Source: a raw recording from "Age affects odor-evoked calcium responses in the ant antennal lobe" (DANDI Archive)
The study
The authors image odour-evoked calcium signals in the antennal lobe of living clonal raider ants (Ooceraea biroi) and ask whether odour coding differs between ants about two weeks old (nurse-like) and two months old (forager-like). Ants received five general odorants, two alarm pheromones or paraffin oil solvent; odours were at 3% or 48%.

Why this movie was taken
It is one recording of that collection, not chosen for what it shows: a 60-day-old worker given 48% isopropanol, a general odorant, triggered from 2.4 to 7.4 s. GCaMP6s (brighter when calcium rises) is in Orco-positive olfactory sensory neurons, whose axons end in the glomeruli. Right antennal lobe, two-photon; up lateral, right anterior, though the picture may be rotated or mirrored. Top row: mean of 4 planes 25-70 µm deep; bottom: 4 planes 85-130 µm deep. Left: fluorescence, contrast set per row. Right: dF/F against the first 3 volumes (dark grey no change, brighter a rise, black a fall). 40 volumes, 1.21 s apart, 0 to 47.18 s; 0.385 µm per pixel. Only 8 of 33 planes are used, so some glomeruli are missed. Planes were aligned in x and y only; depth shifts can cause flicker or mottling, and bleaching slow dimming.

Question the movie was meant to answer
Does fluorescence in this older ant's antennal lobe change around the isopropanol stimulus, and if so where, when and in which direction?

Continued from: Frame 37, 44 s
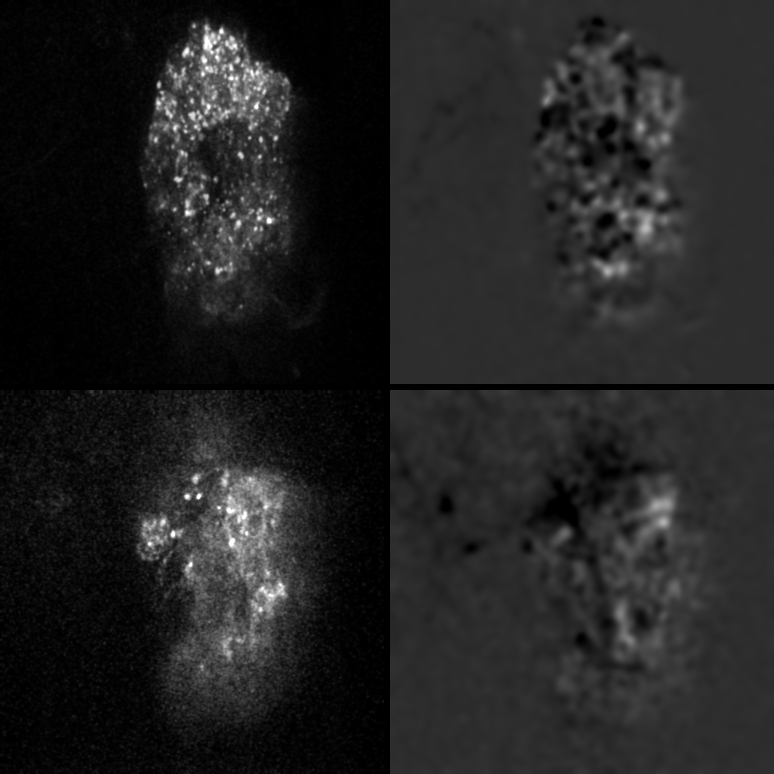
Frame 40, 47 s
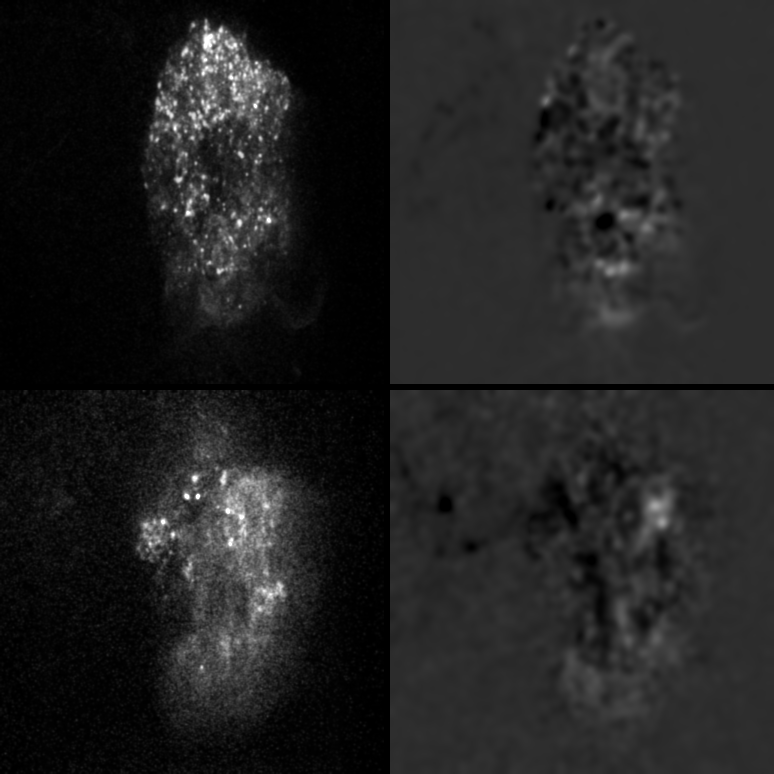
The ant's antennal lobe probably keeps rocking as it moves closer to its starting depth, so the recording ends, almost 40 s after the isopropanol trigger, with most superficial terminals nearer their original arrangement. The superficial mosaic softens markedly by 47 s and puncta refill much of the axon-poor middle, although one compact fall just medial to it persists. The return is uneven: the deep lateral fall eases at 45 s, returns at 46 s and eases again, so the recovery I noted at 44 s was not steady. A diffuse medial rise flares at both depths at 45 s and then weakens, as shared movement would produce.

At depth, a fall through the middle strengthens while the crescent loses its streaks but keeps a compact bright core. Raised calcium there remains possible, but its late growth does not fit the pulse.

The isopropanol response has ended. The posterior patch is back at rest and the lateral patch only about 10% above it, a small remainder that could be depth offset. The fine processes posterior to the lobe finish a third or more below their starting level, probably through bleaching or loss of focus. A weaker response elsewhere could still be masked by movement or lie outside these eight planes.

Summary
Olfactory receptor neurons in the antenna send Orco-positive axons into the antennal lobe, where neurons sharing a receptor typically converge on one glomerulus. GCaMP6s reports calcium in these axons and their terminals. The terminals were quiet at 0 s. Deep terminals shifted by 4 s, and by 5 s two things happened together: the lobe was displaced, turning the superficial planes into a mosaic of rises and falls, and a few sites gained calcium.

A lateral superficial patch reached about 50% above rest at 6-8 s and a posterior one about 65% at 7-8 s. Fine labelled processes posterior to the lobe rose by about 70%. The processes were almost back to rest by 17 s, and the patches faded over 20-30 s. Further jolts came at 18-21, 29 and 34 s without reviving these signals. By 47 s most superficial terminals were nearer their starting arrangement and the deep lateral fall had largely eased, though a compact core of a slowly growing deep crescent remained.

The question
Yes, probably, with movement on top. Fluorescence rises at the lateral and posterior superficial patches and in the posterior processes, starting between 3.6 and 4.8 s, peaking around 6-8 s and then decaying. Averaged over the superficial lobe it rises by about 9%. Three things favour calcium over displacement. The same two patches and the same processes rise during the pulse in this ant's other isopropanol recording. With ethanol the lateral patch and processes rise too, the patch later and more weakly, while the posterior patch hardly changes. And later jolts that change the superficial pattern as much or more do not reproduce the rise, whereas an anteromedial spot that does follow the jolts is best read as movement. Falls in the superficial middle and deep lateral edge are probably displacement. No deep glomerulus responds convincingly. No solvent recording was compared, so airflow cannot be excluded, and a single ant says nothing about age.

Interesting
1. The terminal signals outlast a 5 s pulse by far, falling to half only by about 17-21 s. Lingering odour, continued firing or slow calcium clearance could each explain this; fly receptor axons also show prolonged responses (PMC5960692). I am fairly confident of the slow decay, unsure of its cause. Measuring odour at the antenna while recording from sensilla would separate them.

2. The lobe first moves close to the time the terminals respond, and with ethanol both come later, so the ant may be reacting to the odour or air pulse. The jolts at 18-21, 29 and 34 s need another cause, such as spontaneous muscle or haemolymph pumping. I am moderately confident. Recording muscle activity during solvent and odour trials, with a calcium-insensitive red marker, would test this.

3. Some glomeruli appear as rings of terminals, notably an anterior deep cluster at 34 s that is filled at 0 and 47 s. Receptor axons may occupy the rind, as in bees and hornets (PMC4148592, PMC5469875), leaving the core to other neurites. I am moderately confident. Fine depth stacks with labelled projection neurons, or electron microscopy, would test it.

